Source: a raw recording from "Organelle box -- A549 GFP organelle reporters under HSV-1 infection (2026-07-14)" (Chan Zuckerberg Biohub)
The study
Live A549 human lung adenocarcinoma cells, each well carrying one GFP-tagged organelle marker, are left uninfected or infected with mCherry-tagged herpes simplex virus 1 (MOI 3) and imaged every 3 h on a spinning-disk confocal. The collection lets organelle patterns be compared with and without infection.

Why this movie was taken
It is one uninfected control field (well A2) of 18 for this marker; 32 infected fields were also filmed. Nobody chose it for what it shows. Top left: GFP, labelled EDC4 (P-bodies), but the name is doubtful; the pattern matches ATG101 (autophagosome formation sites) on other plates, so lines may have been swapped. Top right: label-free phase, one plane. Bottom left: viral mCherry, one plane. Bottom right: Hoechst (DNA), one plane. 0.351 µm per pixel; 7 frames, 0 to 18 h after virus was added to the infected wells. GFP is a maximum projection that may not span the cells' depth; fluorescence has gamma 0.7 and fixed contrast, and can saturate. No bleaching, drift or focus correction. Cells can move, divide or detach unseen between frames.

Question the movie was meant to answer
Without virus, how do the GFP pattern, cells and nuclei look over 18 h, and does anything change?

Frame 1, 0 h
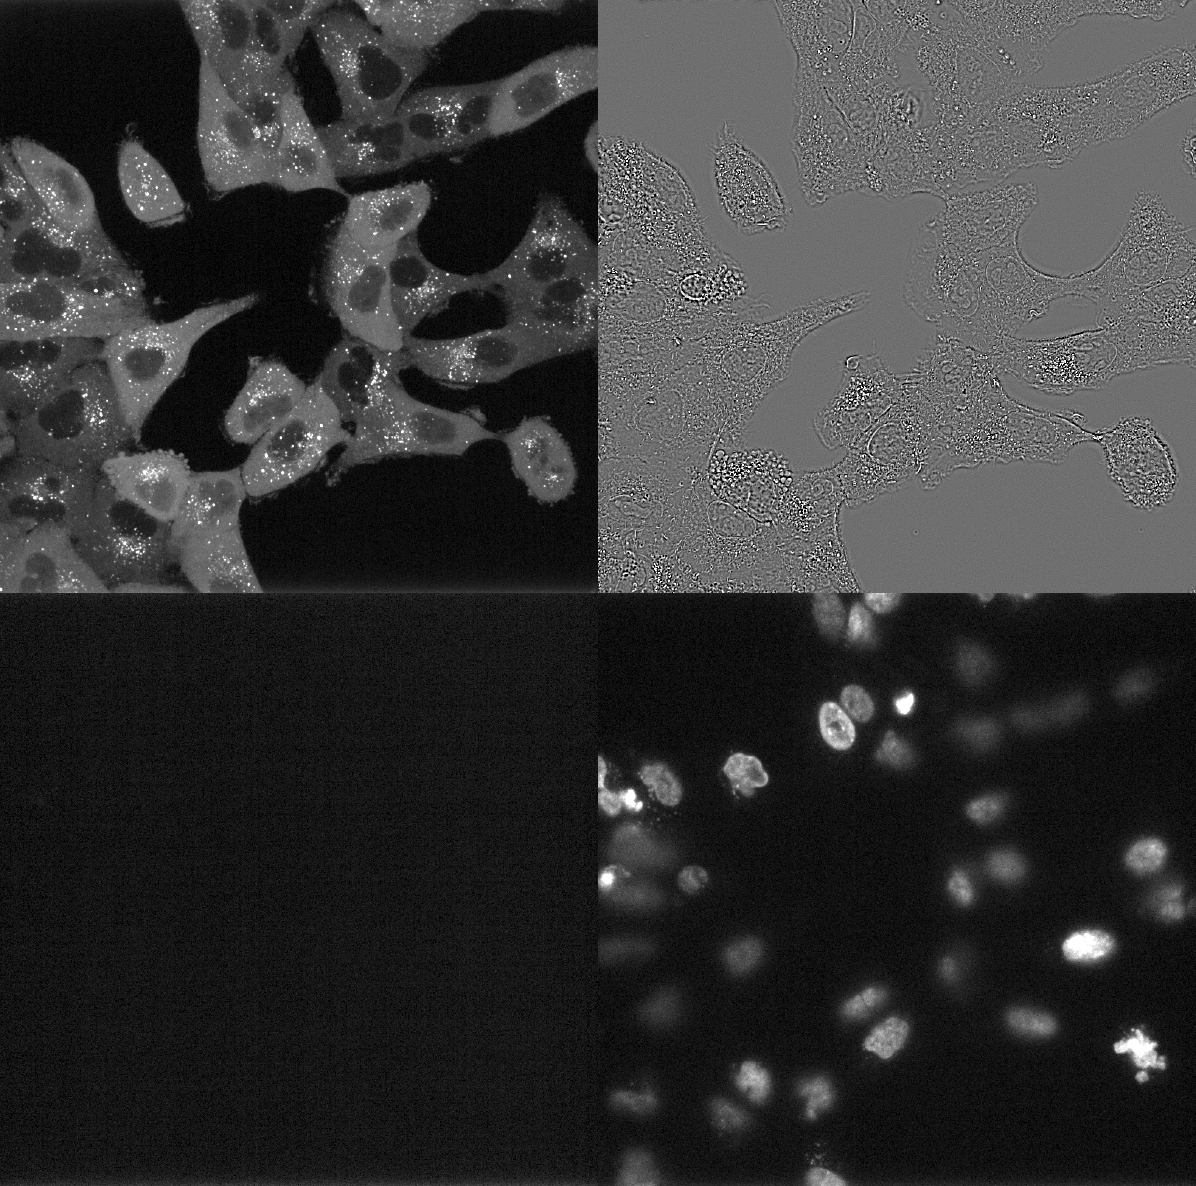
These A549 cells, a lung adenocarcinoma line, are growing uninfected as a loose epithelial sheet covering about 60% of the field, and they set the baseline against which HSV-1 effects will be judged. The viral mCherry channel is dark, as expected. The GFP-tagged protein exists in two pools: a diffuse one filling the cytoplasm and largely kept out of nuclei, and bright puncta, dozens in many cells. If the tag is EDC4, the puncta are P-bodies, condensates where decapping factors gather with untranslated mRNA. If it is ATG101, they mark ULK1-complex sites where autophagosomes start. Many cells crowd their puncta beside the nucleus, which probably fits an autophagy or endomembrane compartment better than typically scattered P-bodies, but position cannot settle identity.

Most cells look healthy and adherent: they are spread, in contact with neighbours, and some extend tapered processes into open substrate, leaving room to migrate and divide. Reporter level varies from cell to cell. Not all are well: a rounded cell tethered to its neighbour by a thin strand has clumped, very bright DNA, suggesting apoptosis or abnormal mitosis; another has a knobbly, blebbing edge. Some death has already happened: compact, very bright Hoechst bodies sit at the left edge and over the upper group, and a crumpled, refractile cell with dim, speckled DNA lies on the left of the sheet. Blurred nuclei are mostly outside the single Hoechst plane, so their dimness says little about DNA content.

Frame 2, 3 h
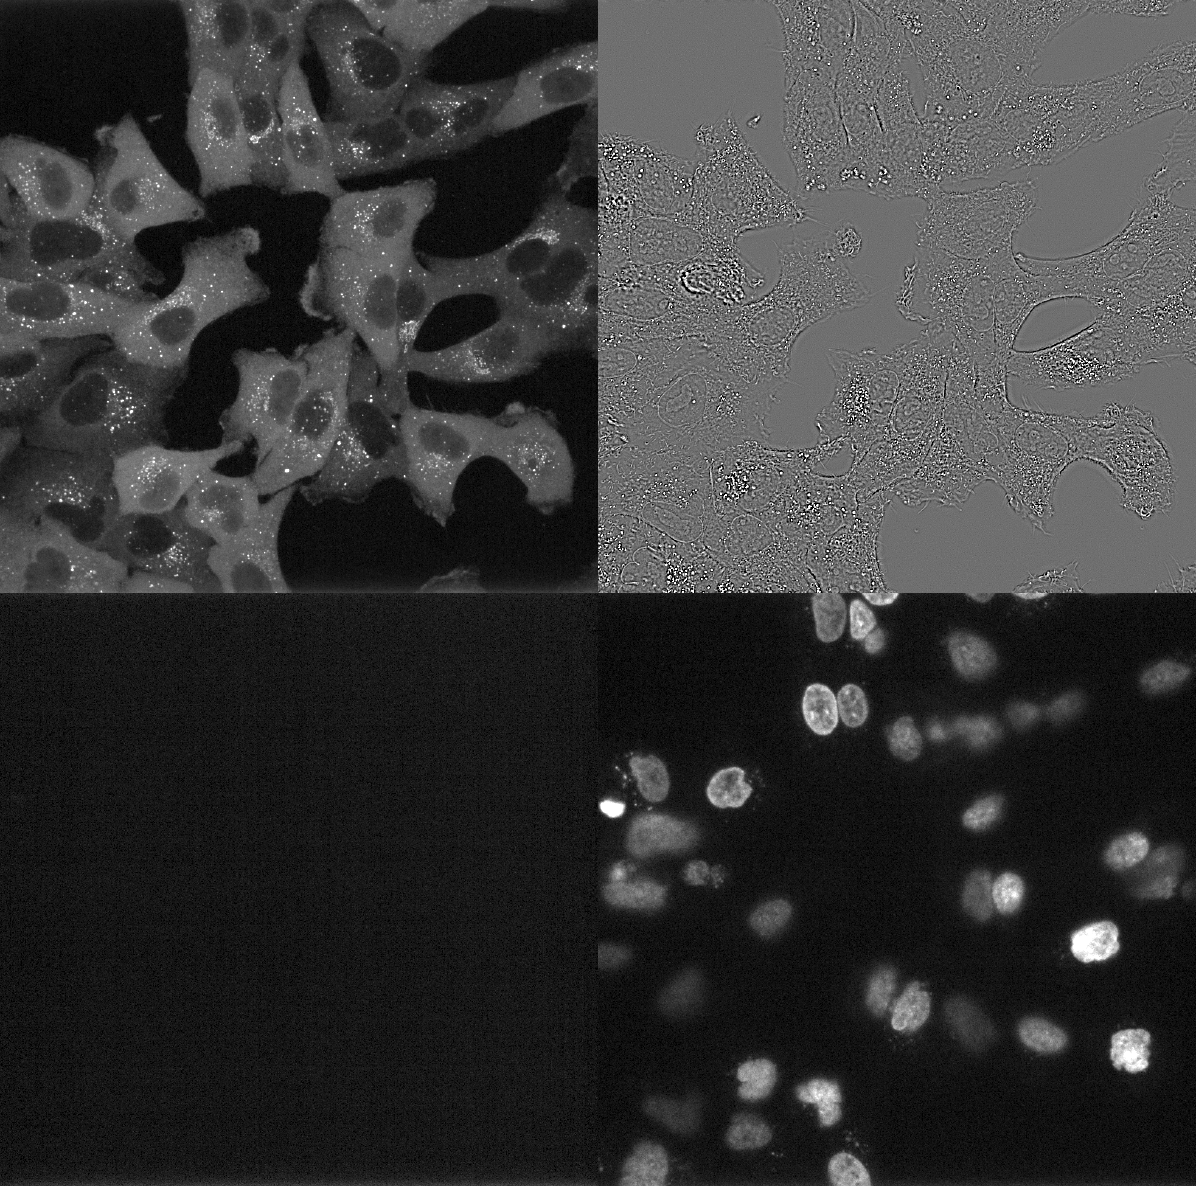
The uninfected cells are spreading and flattening onto the open substrate, raising their cover from about 60% to 71% of the field. The isolated oval cell is now a broad triangle touching the sheet, the tapered cell has widened its process into a lamella with a ruffled tip, and the blebbing cell has smoothed its edge and put out an extension. So many cells spreading at once probably reflects recovery from handling, with actin-driven protrusion and new adhesions, more than individual cells settling after division. More nuclei are sharp, consistent with flattening, though a focus shift could do the same.

The tethered cell has also respread, with its DNA still bright but in one lumpy mass, so apoptosis now looks unlikely for it.

GFP puncta persist, often beside nuclei, but their summed signal has fallen by about 40%. The diffuse pool is about 11% dimmer where cells have spread, yet its total over the field is unchanged or slightly higher, so bleaching cannot explain the loss of puncta. Easing stress could be dispersing either P-bodies or autophagy sites. However, while two other uninfected fields lost about a quarter of their punctate signal in the same interval, a third gained about half, so projection depth or focus at the first time point may contribute. mCherry remains dark.

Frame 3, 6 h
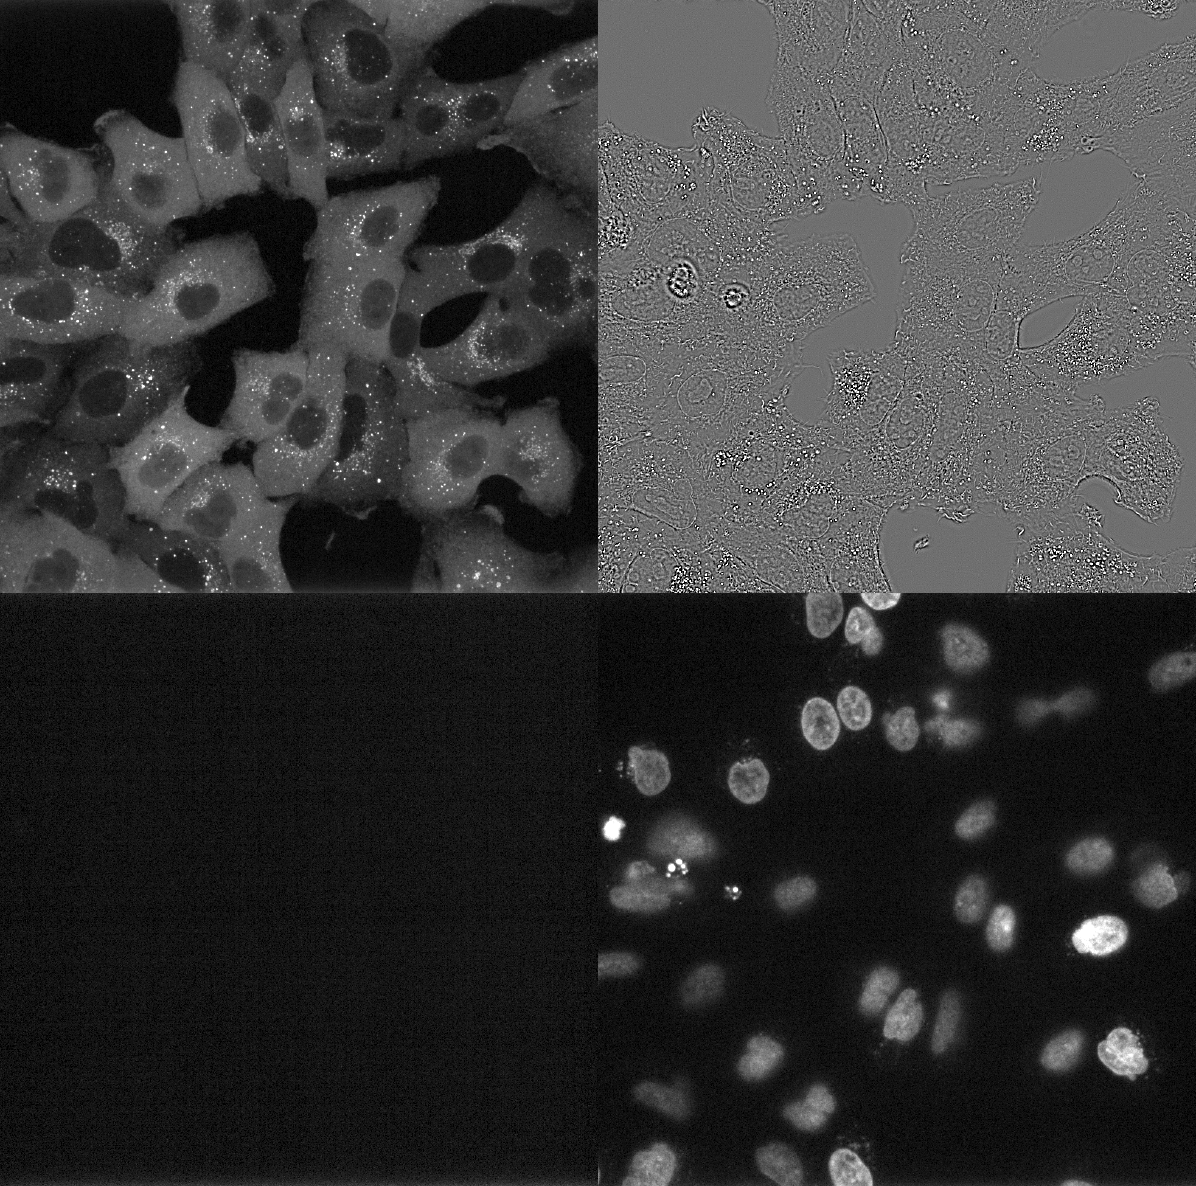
One cell appears to have finished dying while the sheet around it kept spreading. The dark, crumpled, refractile body that lay on the left of the sheet at 0 and 3 h, over dim, speckled DNA, is gone; in its place are now two round bodies, each holding a cluster of small, intensely Hoechst-bright balls. Condensed DNA packaged this way is typical of apoptosis, in which caspases cleave nuclear scaffolds and actomyosin blebbing divides the cell. Neither body stands out in GFP, perhaps from protein loss or because both sit above the imaged planes. A compact Hoechst-bright body at the left edge, present since 0 h, also persists. Without virus, this is background death that infected wells must be compared against.

Neighbouring cells look intact. The cell beside the debris has replaced its ruffled tip with a broad lamella, the formerly isolated upper-left cell now abuts the upper group, and others have moved in from the right and below, although the gap beneath that group is only narrowed. Several notched or lumpy nuclei are smoother, consistent with flattening. GFP puncta remain clustered beside many nuclei, and their summed signal is within about 5% of the 3 h value, so dispersal is not continuing steadily. mCherry stays dark.

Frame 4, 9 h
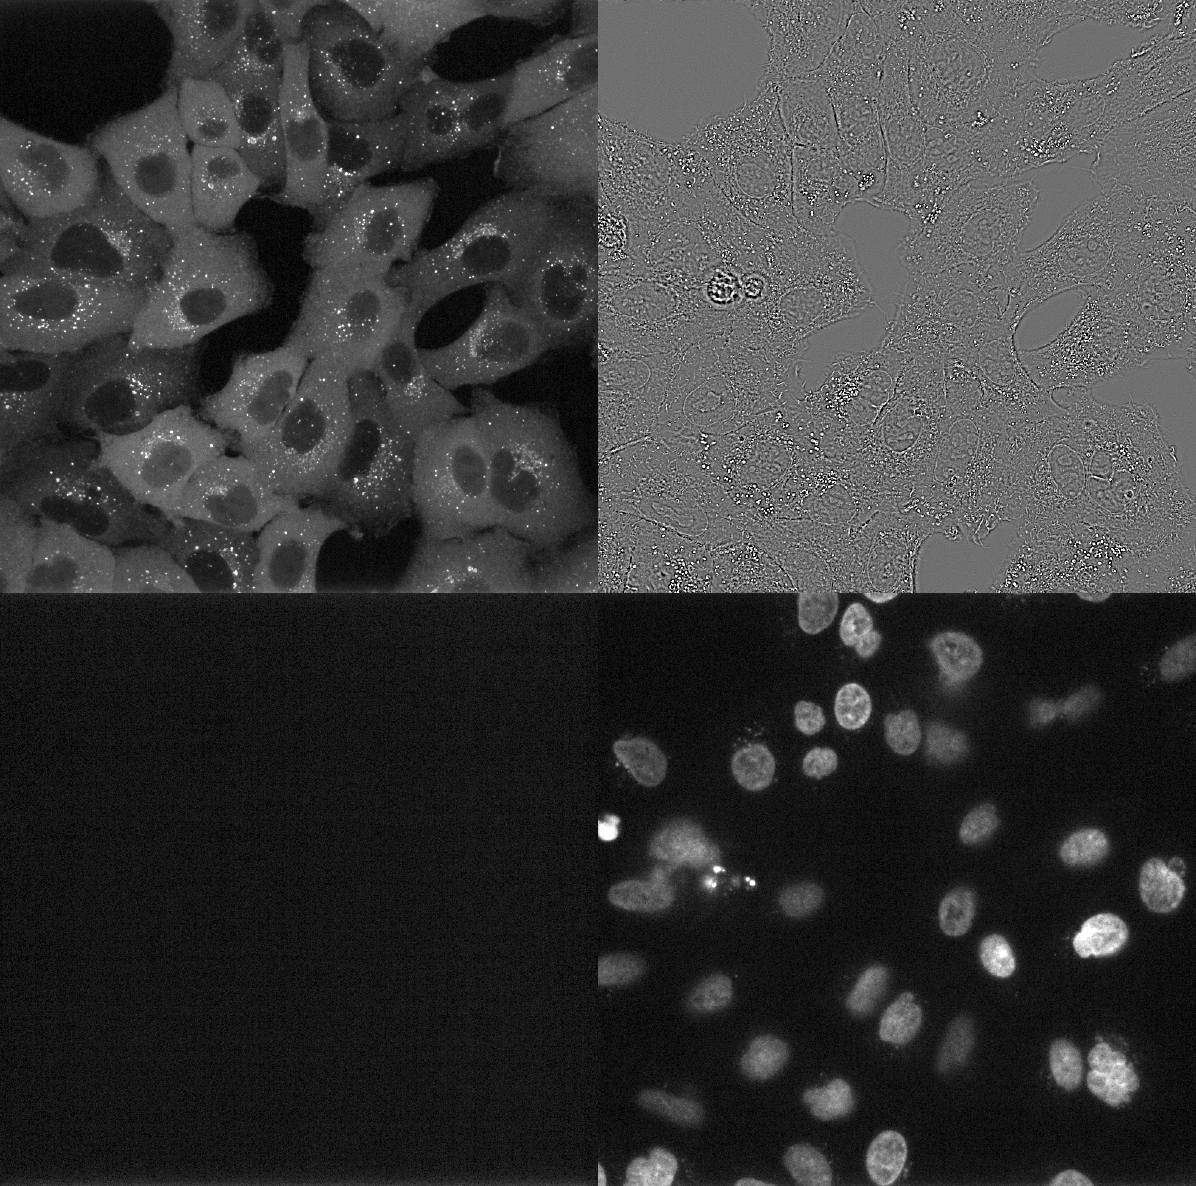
One cell in the upper sheet has completed mitosis, so this uninfected population is proliferating as well as spreading. The tall cell left of the narrow upper group is now two small, neighbouring cells, each with a compact nucleus about half the area of the original. Rounding, chromosome segregation and cytokinesis all fell unseen within these 3 h. Both daughters contain diffuse GFP and puncta, so the marked structures were either partitioned between them or rebuilt after division.

Cells keep advancing into the bottom and central gaps, probably by lamellipodial crawling. The two lower-right cells have filled the notch between them and drawn their nuclei close together. Their shared border is unclear, so overlap and fusion both remain possible; the larger nucleus stays strongly lobed.

The apoptotic bodies now lie side by side, perhaps carried by moving cells or being engulfed. Perinuclear puncta persist and are more conspicuous in a few central cells, without a sheet-wide shift, and mCherry remains dark.

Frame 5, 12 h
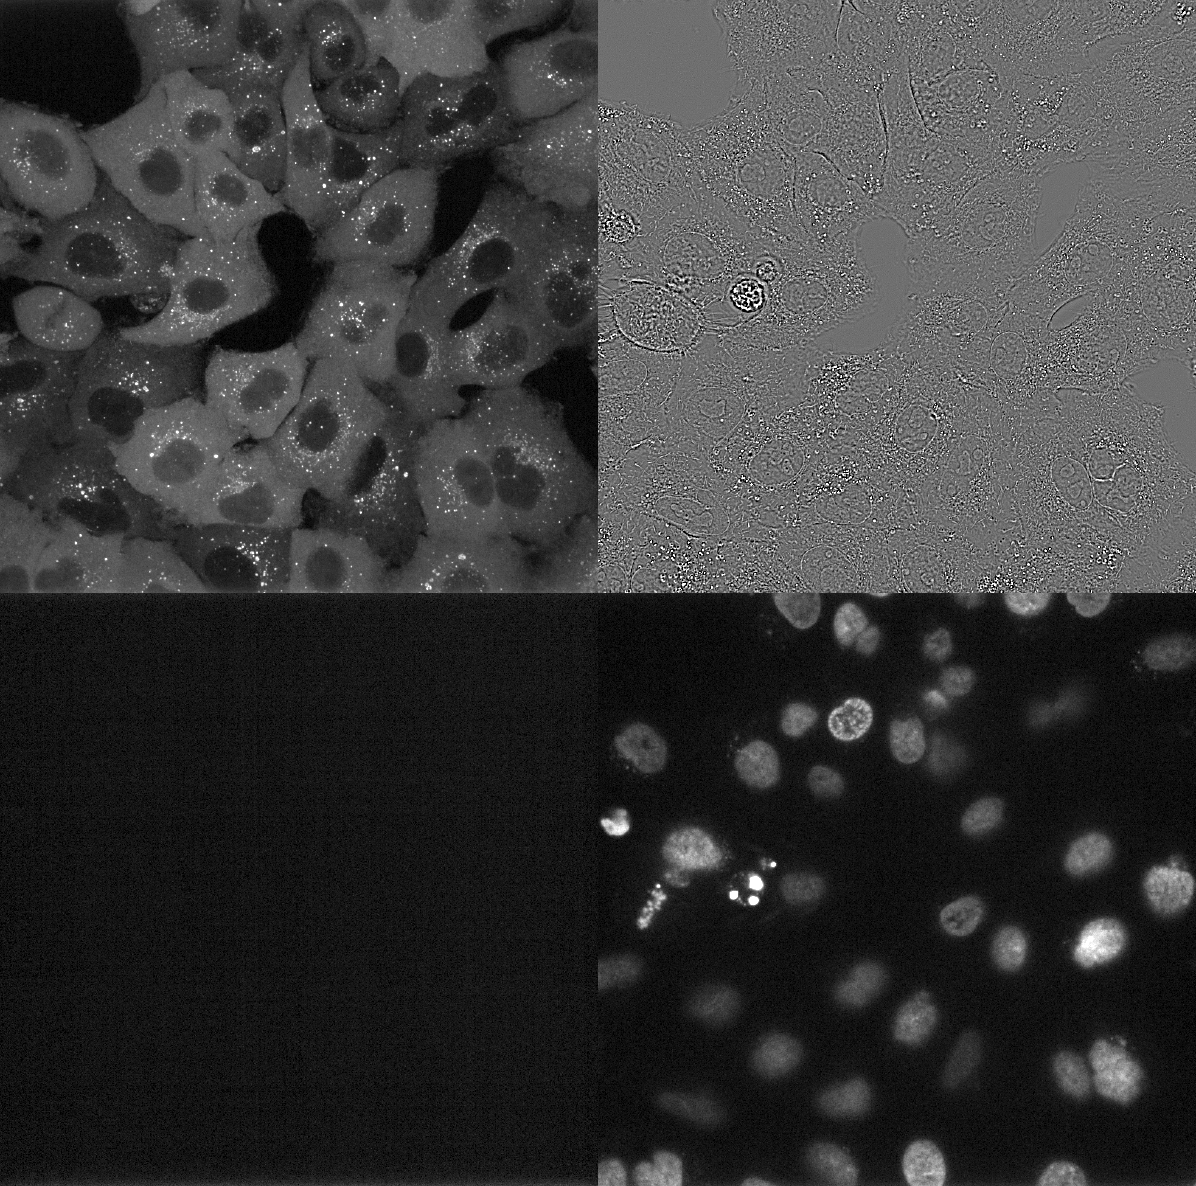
Several cells have entered or completed mitosis, so the uninfected sheet is still cycling. The flat cell left of the apoptotic debris has rounded up into metaphase: its Hoechst-stained chromosomes form a narrow bar, diffuse GFP fills the former nuclear area except along that plate, and thin fibres, probably retraction fibres, extend from its edge. Its puncta are fewer and scattered, with roughly a fifth of their 9 h signal. Either marker could do this. P-bodies disassemble as cells enter mitosis [PMC3534667]. CDK1 is reported to repress autophagosome initiation then [PMC7138195], although another study finds mitotic autophagy active even with ULK1 and ATG13 diffuse [PMC7282624]. Rounding could also move material beyond the projected depth.

In the upper sheet, one large cell is now two closely apposed, rounded cells with small nuclei. The bright, blurred Hoechst body beside them is probably older material, since a similar one lay close by at 6 h. A cell in the narrow upper group has condensed, reticulate chromatin within a smooth outline, probably prophase. The earlier daughters have spread and moved their nuclei apart.

Rounding has opened a space around the debris, whose larger body now shows dim GFP as a neighbour curves around it; engulfment remains unproven. Other cells have filled most of the bottom gap. Interphase puncta persist, and mCherry stays dark.

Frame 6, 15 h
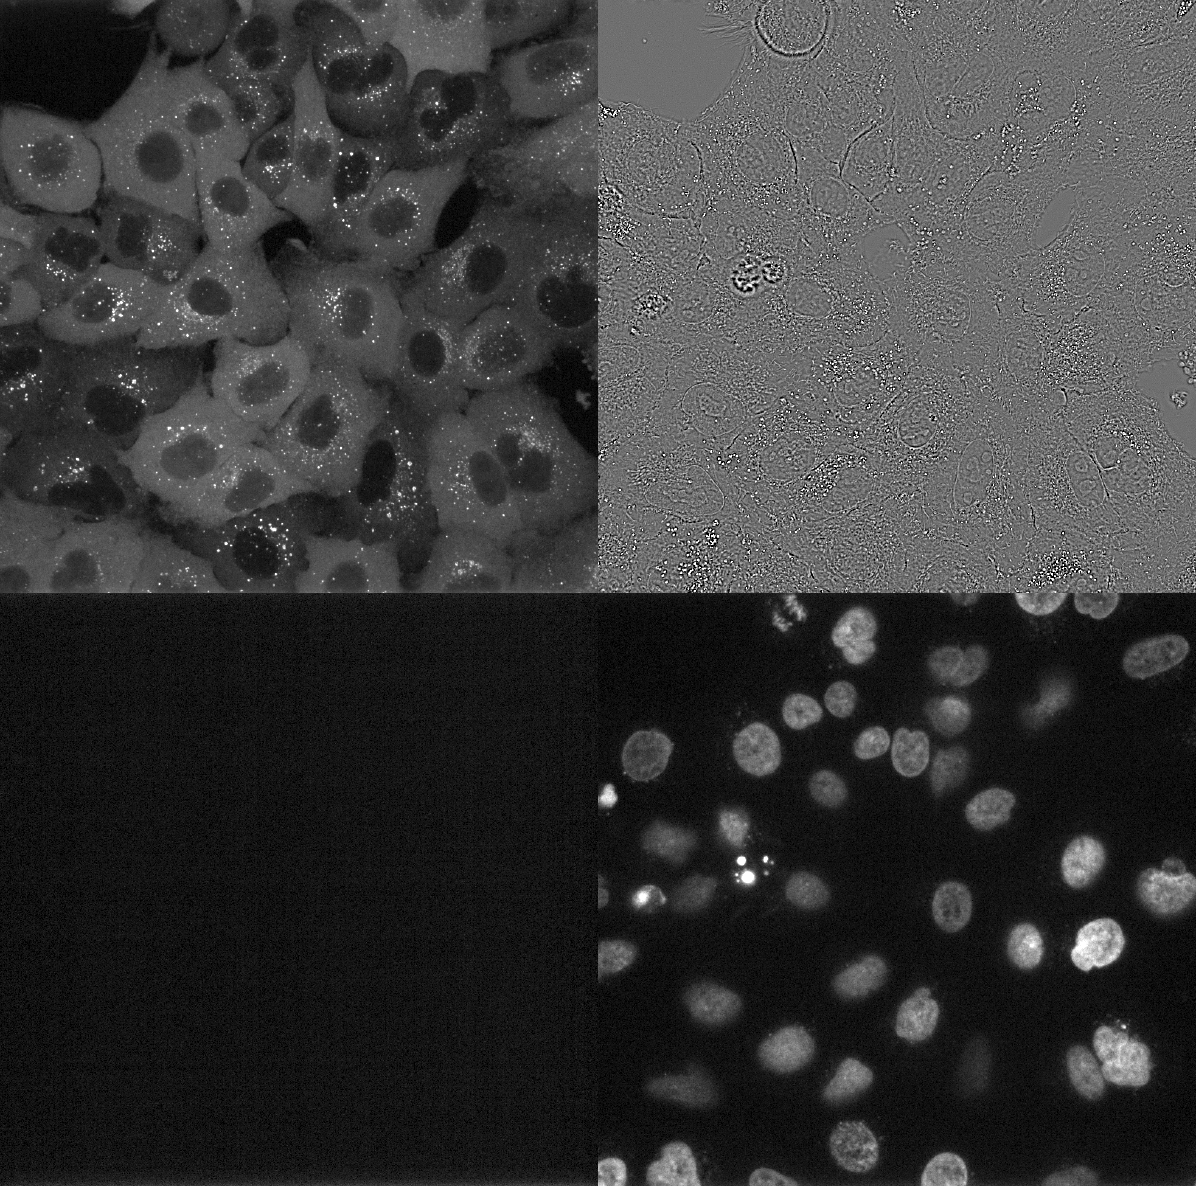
Mitosis now dominates this interval: the metaphase cell beside the apoptotic debris has exited division and respread, probably as two cells, one at the field edge. The better-seen one has excluded diffuse GFP from its nucleus again and carries a bright perinuclear cluster, so puncta reassemble within 3 h of metaphase, as either candidate marker could. The dim neighbour with the large nucleus also appears to have become two cells, and the prophase-like cell in the narrow upper group is now two with small nuclei.

At the top edge another cell has rounded up on retraction fibres; its chromosomes form ragged clumps (prometaphase or early anaphase) and its GFP is mostly diffuse, with about a tenth of its 12 h punctate signal, repeating the mitotic loss of puncta.

The upper-sheet pair, two separate rounded cells at 12 h, now share what looks like one outline around two touching nuclei. Nuclear division is clear, but the cleavage furrow may have regressed to leave a binucleate cell; respread daughters overlapping is the alternative.

The apoptotic bodies persist. The bright Hoechst body near the new daughters is probably old debris coming into focus, because a refractile body with the same bright core and granular rim lay in this area at 0 h. Gaps continue closing, and mCherry stays dark.

